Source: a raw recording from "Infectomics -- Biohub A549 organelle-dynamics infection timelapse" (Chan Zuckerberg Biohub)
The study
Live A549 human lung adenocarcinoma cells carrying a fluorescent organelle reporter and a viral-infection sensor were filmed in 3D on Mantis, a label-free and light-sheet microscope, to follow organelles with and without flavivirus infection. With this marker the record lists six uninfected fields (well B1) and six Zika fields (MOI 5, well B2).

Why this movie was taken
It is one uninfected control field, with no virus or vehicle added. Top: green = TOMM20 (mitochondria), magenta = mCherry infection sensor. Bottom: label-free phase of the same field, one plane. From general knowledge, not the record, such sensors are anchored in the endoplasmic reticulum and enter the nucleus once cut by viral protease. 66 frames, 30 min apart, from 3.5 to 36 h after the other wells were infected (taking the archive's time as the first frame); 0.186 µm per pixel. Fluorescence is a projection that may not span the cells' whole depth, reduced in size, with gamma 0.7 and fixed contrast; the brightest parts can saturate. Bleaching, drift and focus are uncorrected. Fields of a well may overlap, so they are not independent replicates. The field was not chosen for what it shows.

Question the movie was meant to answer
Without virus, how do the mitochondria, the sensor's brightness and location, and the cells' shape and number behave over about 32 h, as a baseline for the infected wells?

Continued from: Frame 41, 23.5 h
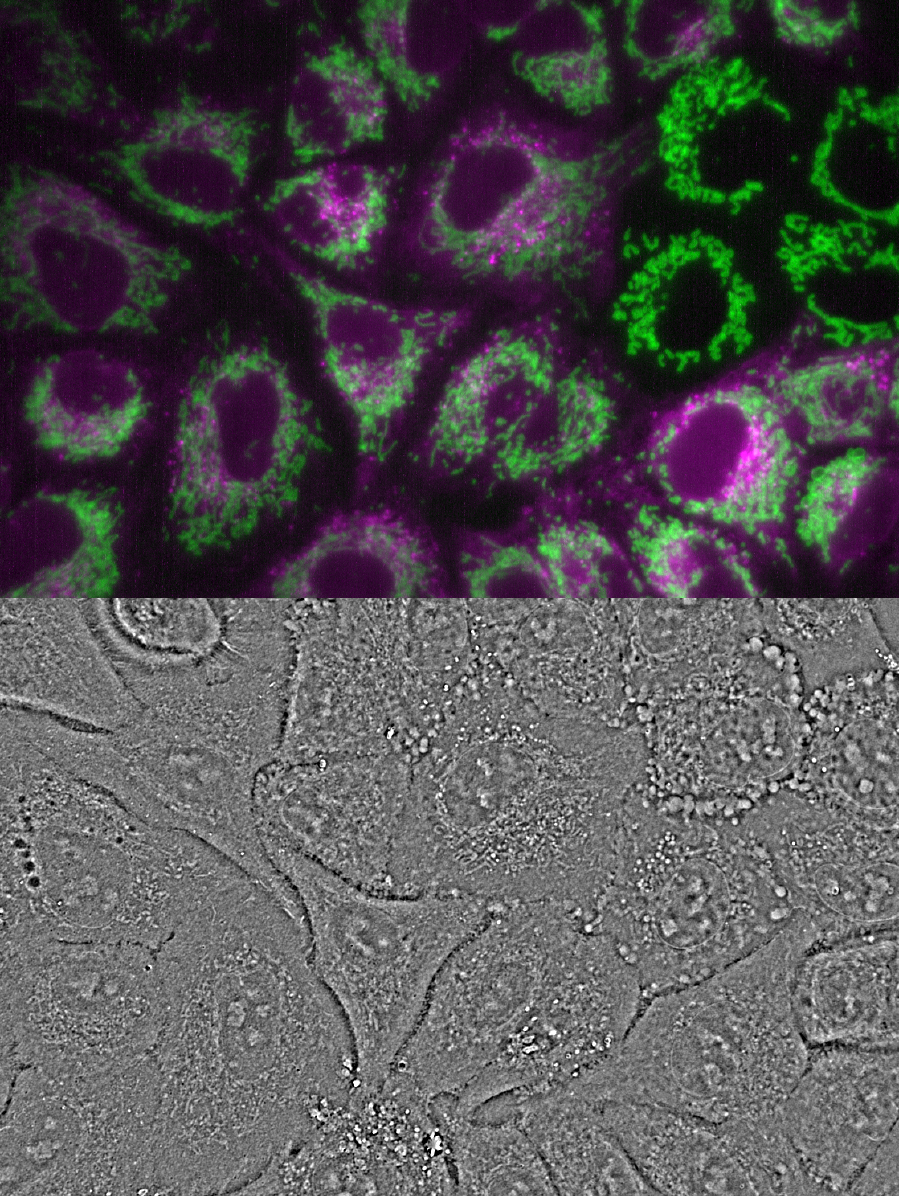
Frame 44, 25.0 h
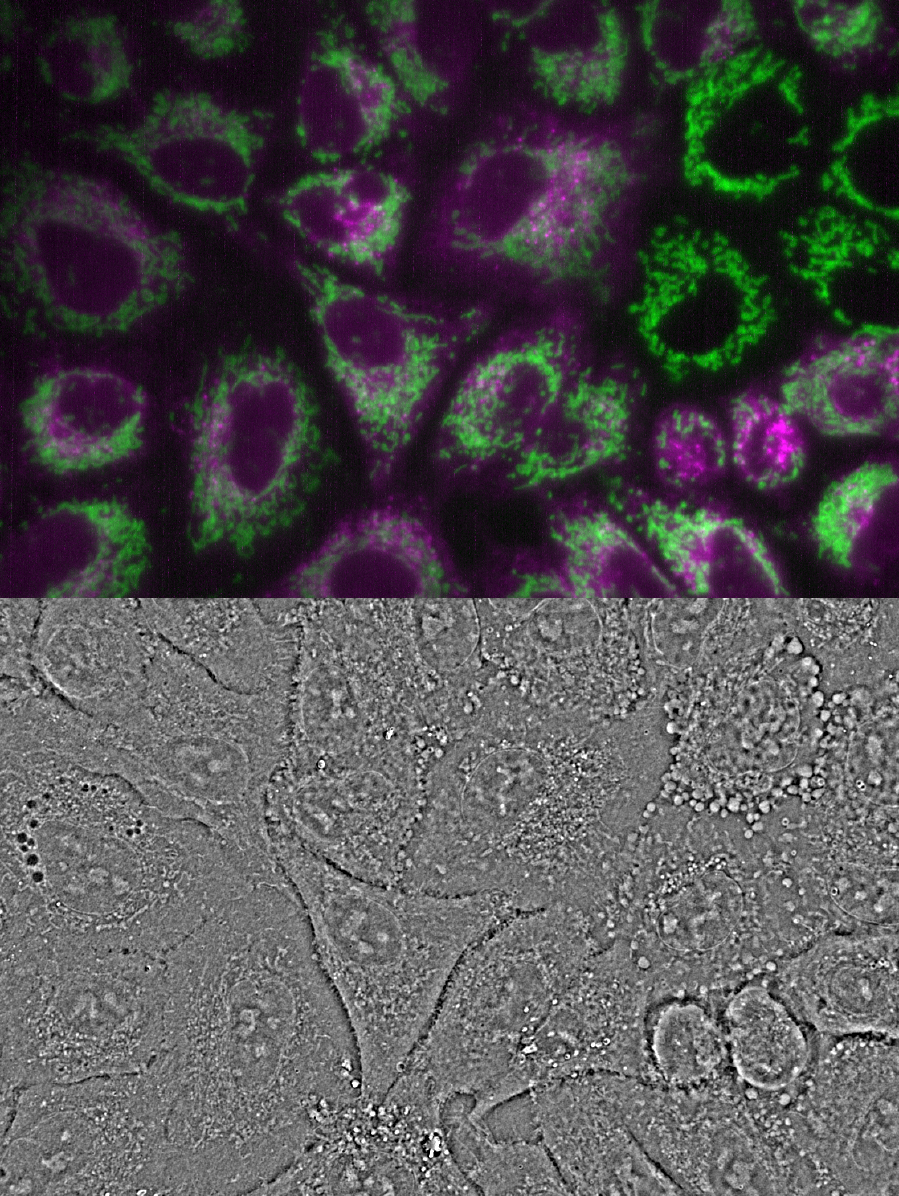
The cell with the strongest nuclear sensor divides, so it was alive and cycling despite a signal that could be mistaken for infection. It is still flat with a bright nucleus at 24.0 h. By 24.5 h it has pulled in to a sharp, angular shape, its mitochondrial network has become scattered dots, and diffuse sensor fills the cell around coarse puncta and a dark central gap, probably chromosomes. This fits DRP1-driven fission and envelope breakdown, which would mix any soluble nuclear pool and the envelope's membrane into the cytoplasm. By 25.0 h two round daughters lie side by side, one with a brighter puncta cluster; partition may be unequal, or the projection may miss part of the other. Neither has a distinct nucleus yet.

Two further cells divide near the upper corner of the field. The top-edge cell has flattened by 24.0 h into what is probably one daughter, its puncta regathered, with its sister out of view. Its neighbour, flat at 23.5 h, is a sphere with a wide fringe of retraction fibres at 24.0 h, and by 24.5 h a compact, flattening cell with ringed mitochondria, probably a daughter; a faint nucleus is visible by 25.0 h.

The TOMM20-bright cells' curled mitochondria become straighter, separate short rods, probably through further fission. Sensor-positive cells show no such shift, so it is not simply focus. One bright cell stays heavily blebbed, while its lower neighbour's margin is largely smooth.

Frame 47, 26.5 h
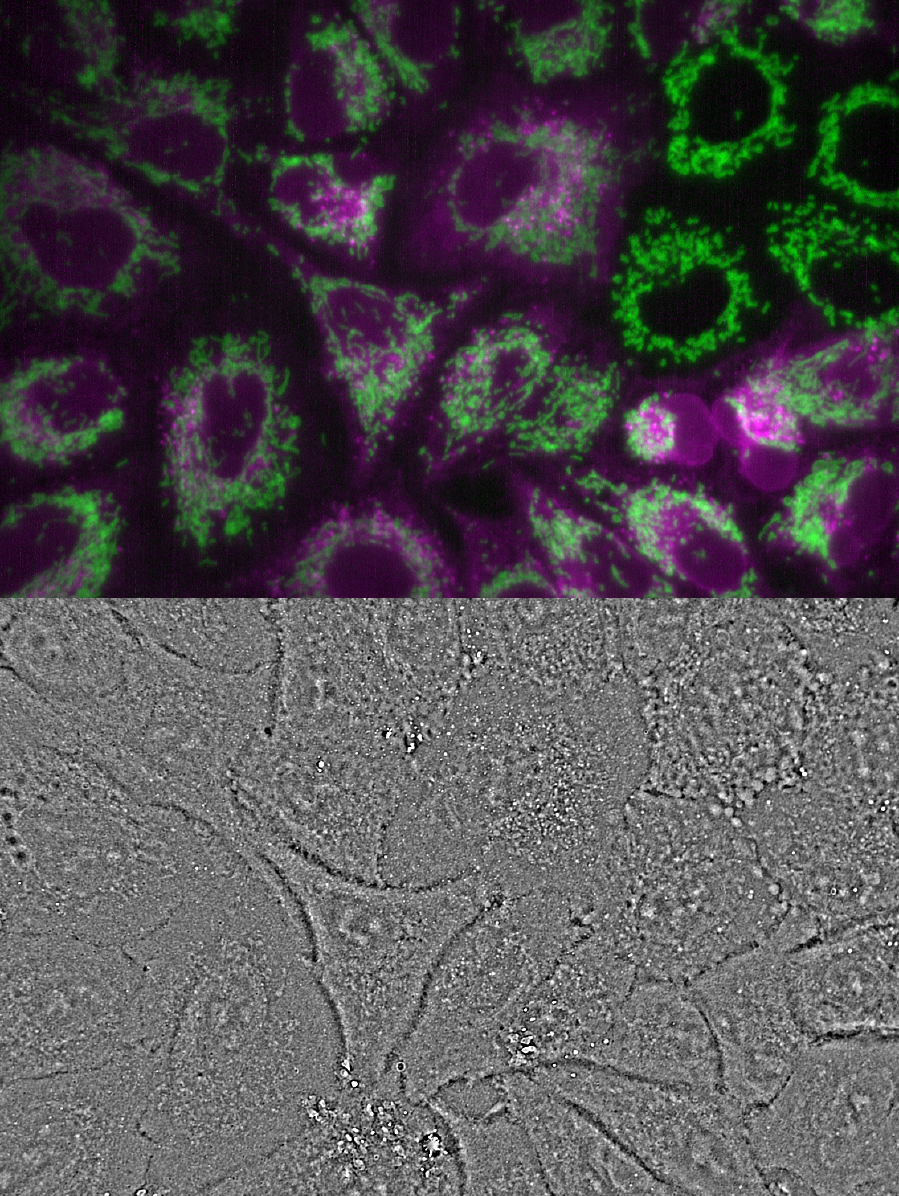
The daughters of the cell with the strongest nuclear sensor re-enter interphase, and that nuclear signal is inherited at about the mother's level. By 25.5 h they have flattened from spheres into wedges, single long nuclei marked by sensor have reappeared facing each other, and mitochondria and puncta are heaped on the far sides, as in earlier pairs. By 26.0 h the nuclei are larger and smooth, with a brighter rim. The rim suggests some sensor sits in the nuclear envelope, which is continuous with the ER; a soluble pool inside is possible too. One nucleus goes from a single long oval at 25.5 h to a crescent wrapped around its organelle cluster at 26.0 h, and by 26.5 h it appears as two lobes. Because one continuous nucleus came first, it was probably folded or indented by the growing cluster near the centrosome, with organelles hiding the link, rather than formed as two nuclei.

No new mitosis appears. The TOMM20-bright cells keep short, separate mitochondria, so their fragmented state persists without death. Threads cross the central wedge-shaped daughter's nucleus at 26.5 h as phase detail also softens, so a depth change, rather than mitochondrial movement, may explain this and the apparently fewer marginal blebs.

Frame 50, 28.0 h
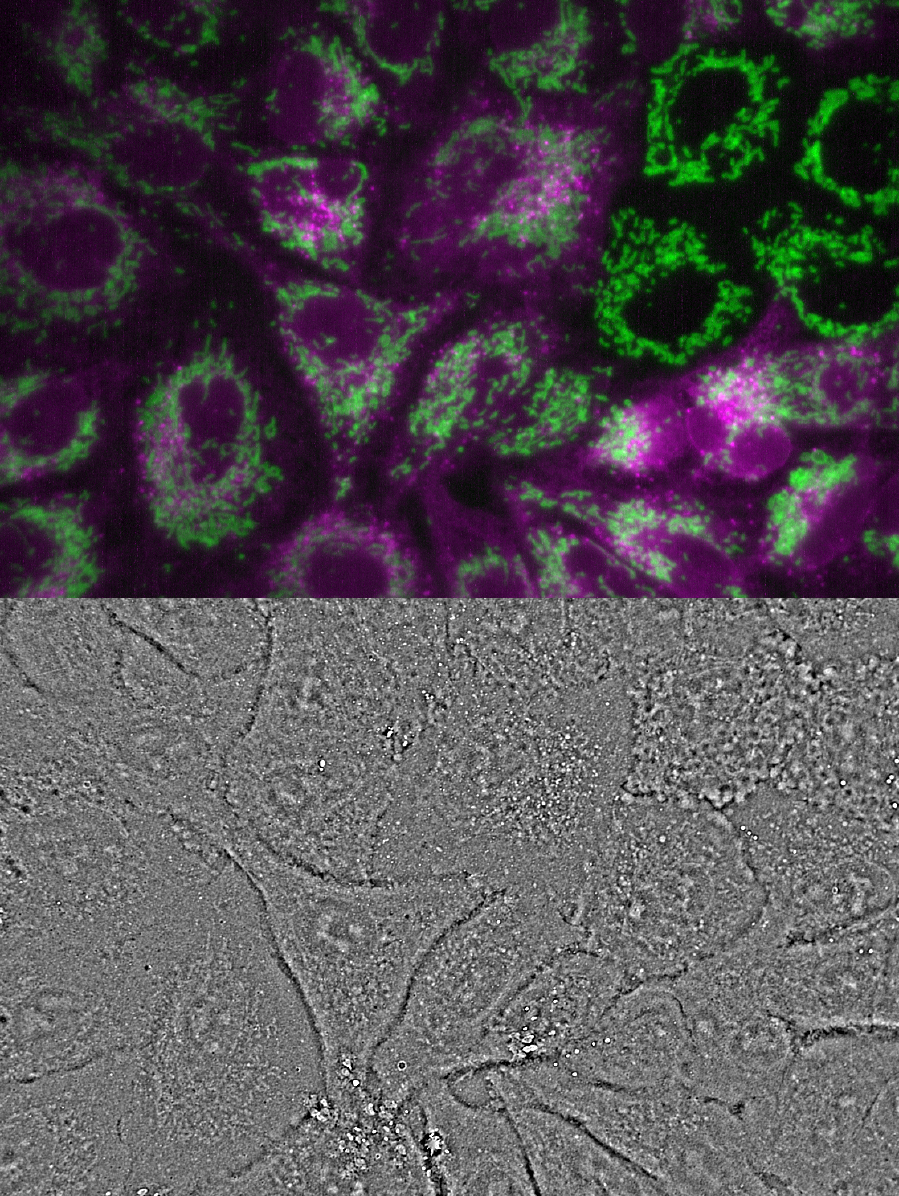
The daughters with the strongest nuclear sensor keep spreading, and their organelles loosen. The tight cap of mitochondria and puncta in one opens from 27.5 h and partly covers its nucleus by 28.0 h, so that nucleus looks less distinct, though its sensor need not have left. The other daughter extends a sensor-filled process between its neighbours from 27.0 h, probably actin-driven spreading. Its two nuclear lobes persist in every frame and lie almost side by side by 28.0 h, each with its own bright rim, so this is not just a patch of organelles over a round nucleus. Since the nucleus was a single crescent at 26.0 h, a deep fold or lobulation is likelier than two nuclei from uneven segregation, though a thin link between the lobes cannot be seen.

No new mitosis appears. The central wedge-shaped daughter's nucleus is clear again from 27.0 h, and coarse blebs are again obvious on the upper TOMM20-bright cell, so both changes at 26.5 h were probably depth effects. The TOMM20-bright cells stay intact with mostly short mitochondria. In a lower-edge cell born at 19.5 h, mitochondria packed beside the nucleus include clear rings, a feature it already had soon after birth. Because TOMM20 marks the outer membrane, these may be looped or swollen mitochondria; either way, rings also occur without virus.

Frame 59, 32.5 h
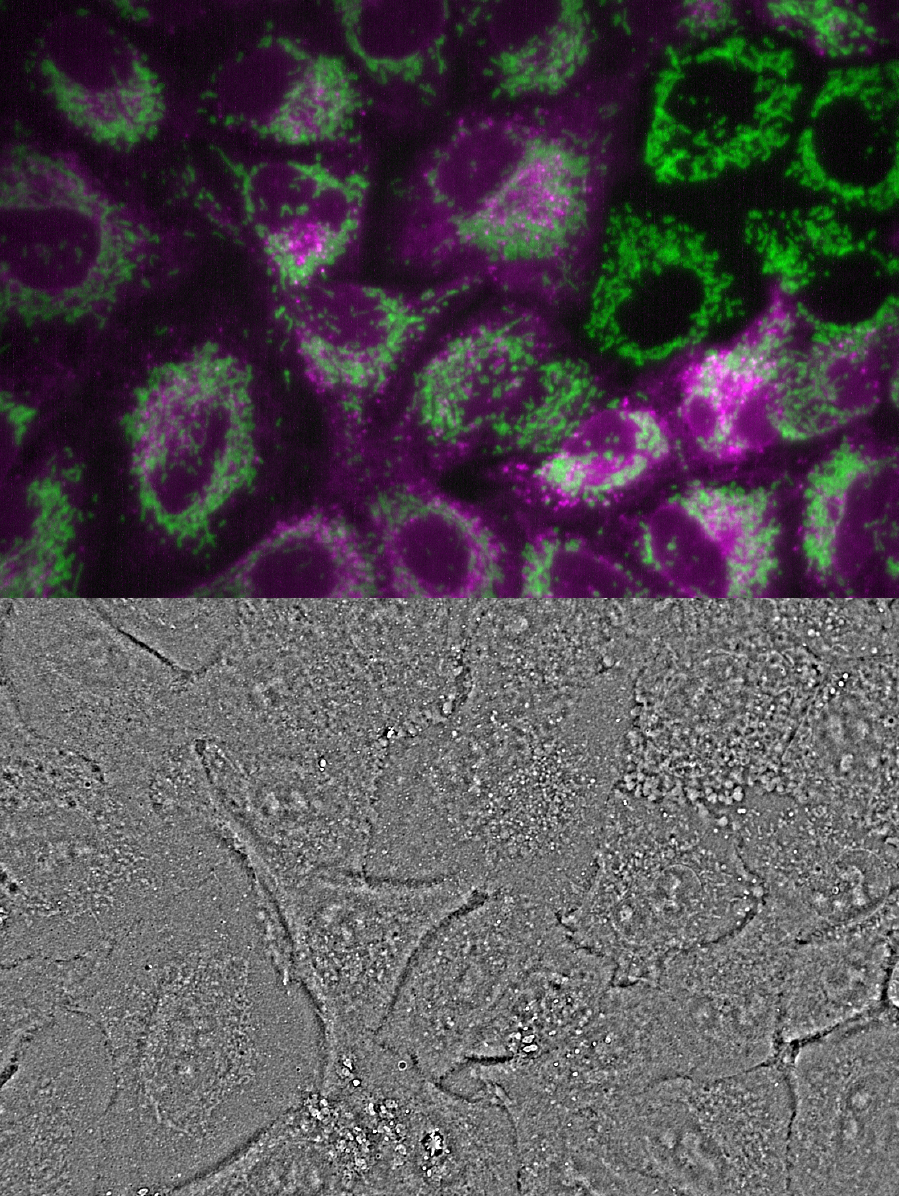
The daughters with the strongest nuclear sensor settle into separate interphase cells, and their nuclei lose contrast against the cytoplasm. One stretches its mitochondrial cap alongside the nucleus by 29.5 h, pulls clear of its sister by 30.5 h, and encloses the nucleus in mitochondria by 32.5 h. The other keeps two rimmed nuclear lobes with organelles packed between them, as expected of a deeply folded nucleus. The nuclear signal itself is no weaker than soon after division; it is harder to see because organelle-rich cytoplasm now crowds around and over it. The inherited level is therefore stable.

No new mitosis is visible. A lower-edge cell gathers its long threads into a crescent by 30.5 h, and the large cell re-forms its own, confirming reversible polarity. An upper-left cell thins to a narrow, mitochondria-lined process by 30.5 h, then probably retracts it. The TOMM20-bright cells' mitochondria pack more densely but remain short, separate pieces, so the fragmented state reached around 25 h persists; the upper cell stays blebbed.

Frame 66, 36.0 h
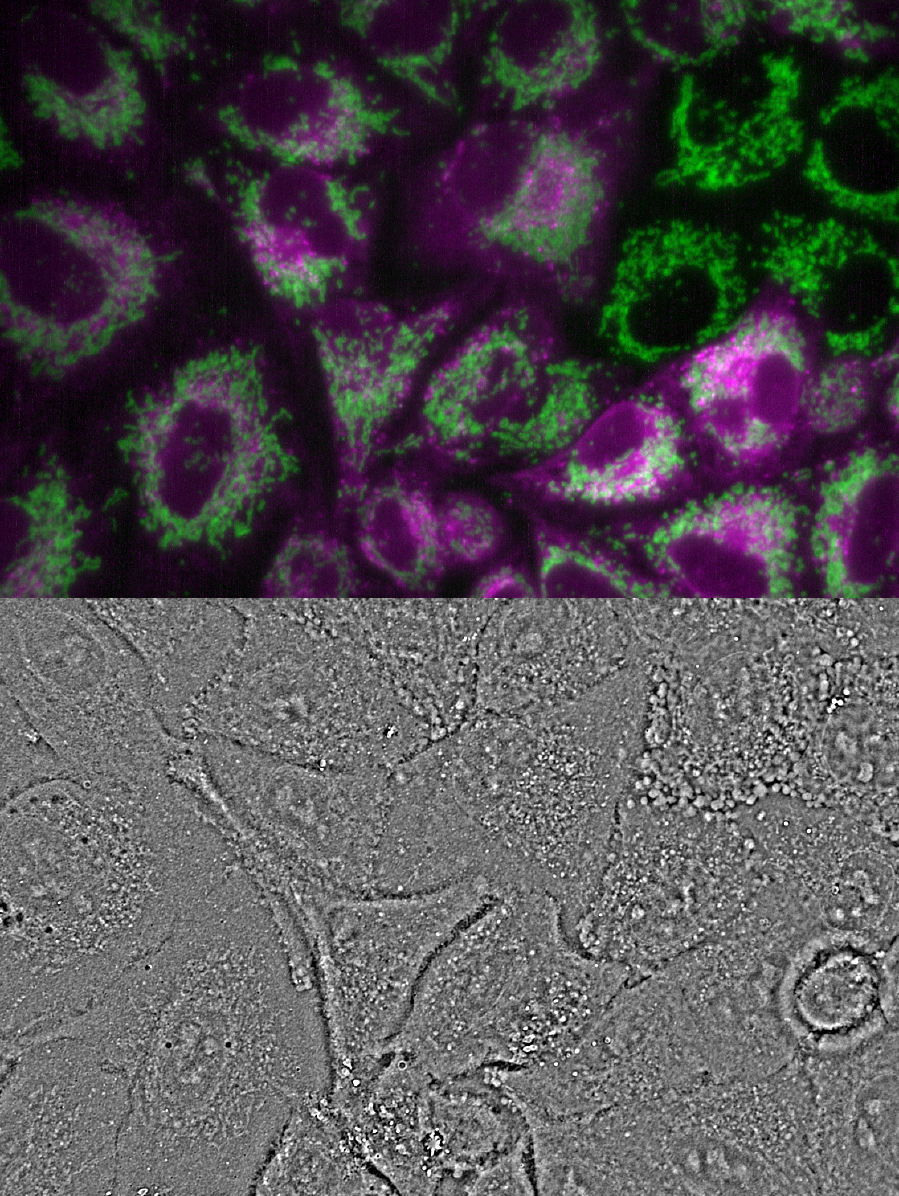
Division resumes after the lull, so the sheet is still proliferating when the film ends. A lower-edge cell rounds into a sphere by 33.5 h and by 34.0 h is two compact daughters; by 34.5 h their sensor puncta are gathered among short mitochondria, and one has a distinct nucleus by 35.0 h. Its neighbour, still flat at 34.5 h, rounds by 35.0 h and has probably divided by 36.0 h, when a cluster of small cells occupies their place. Beside the cell with two nuclear lobes, another cell becomes a sharp sphere at 35.5 h with scattered mitochondria, probably in mitosis; its division is not seen. This is the cell that stayed compact for the first ten hours, so its slow spreading was not permanent arrest, and its interphase lasted about 32 hours or more.

In one daughter with strong nuclear sensor, a smooth nucleus is distinct again from 33.0 h as overlying mitochondria clear. Its sister keeps two unequal lobes, still favouring a folded nucleus.

The TOMM20-bright cells stay sensor-poor, blebbed and alive. A visible nuclear sensor signal, fragmented mitochondria and rounding therefore all occur here without virus, but no nucleus outshines its surrounding organelle-rich cytoplasm.

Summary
These uninfected A549 cells form a growing epithelial sheet whose mitochondria and sensor are rearranged mainly by the cell cycle and cell shape. About 14 divisions were followed to two daughters, four more were partly hidden by the field's edge, and one cell was still rounded at the end; they cluster at 4.5-7, 11.5-15, 18.5-25 and 34-36 h. Before dividing, cells drew in within about half an hour and their mitochondria became short pieces, consistent with CDK1 and DRP1-driven fission [PMC11977278]. Distinct nuclei disappeared from the sensor image, as expected if the envelope breaks down, and often reappeared 0.5-1 h after division. Daughters then spread, and many rebuilt tubular networks; one pair stayed compact for about ten hours, yet one of them rounded for mitosis at 35.5 h. Between divisions, mitochondria formed rings, juxtanuclear crescents or threads along processes, probably carried on microtubules. The strongest nuclear-sensor cell divided at 25.0 h, and its daughters kept about the same nuclear level to 36.0 h. A TOMM20-bright, sensor-poor group divided by 6.0 h; from about 22-25 h its linked loops broke into short pieces (mean connected length from roughly 7-9 to 4 µm) and stayed so, while sensor-positive cells did not change. No cell was seen to die.

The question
Largely answered for location and shape. Without virus, many nuclei show sensor from 3.5 h, and this is lost and regained through division (6.5-7.5, 24.5-26.0 h). But nuclei stay dimmer than the mitochondria-rich cytoplasm around them, at about 0.7 of its level: none of about 400 nuclear readings in this and two other uninfected fields exceeded 1.3 times it, whereas 41 of about 240 did in two Zika fields, clearly from about 14 h. Readings repeat the same cells and cover only nuclei ringed by mitochondria. So a visible nucleus, mitochondrial fragments, rings or rounding alone do not indicate infection, while a nucleus that outshines its cytoplasm probably does. TOMM20 brightness falls about 40% (brightest 1%) in all three uninfected fields, and falls in an infected one too, which suggests bleaching; the sensor's bright level shows no net fall. Its background steps down at 9.0 h and up at 18.5 h in both wells, so these are imaging changes. Cells proliferate, but traffic across the field edges prevents a growth rate, and all uninfected fields share one well.

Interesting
First, the TOMM20-bright cells remained sensor-poor and kept blebbing to 36.0 h. One blebbed already at 3.5 h, so division did not start it, and only this group's mitochondria fragmented late. High TOMM20 reporter expression might disturb mitochondria or cortex, or the lineage may simply differ. I am confident of the association, not its cause. Sorting cells by TOMM20 level, then measuring blebbing, membrane potential and myosin activity, would test this.

Second, the smooth, rimmed nuclear signal returns quickly after mitosis. It could be free mCherry, or ER-anchored sensor in the envelope and over the nucleus (unsure which). Free mCherry is plausible: mCherry can be clipped from fusions in lysosomes [PMC3931630], nonspecific mCherry proteolysis is reported for a related sensor [PMC12336820], and mCherry alone can enter HeLa nuclei [PMC13399571]. Western blotting, photobleaching the nucleus, thin optical sections and a protease-resistant sensor would separate these.

Third, one daughter of the strongest nuclear-sensor cell re-formed a single long nucleus at 25.5 h that became a crescent around its organelle cluster at 26.0 h and two unequal lobes from 26.5 to 36.0 h. Folding around the centrosomal organelles is likelier than two nuclei from a segregation error (moderately sure). Full-depth DNA and lamin imaging through mitosis, across light doses, would test this and phototoxicity.

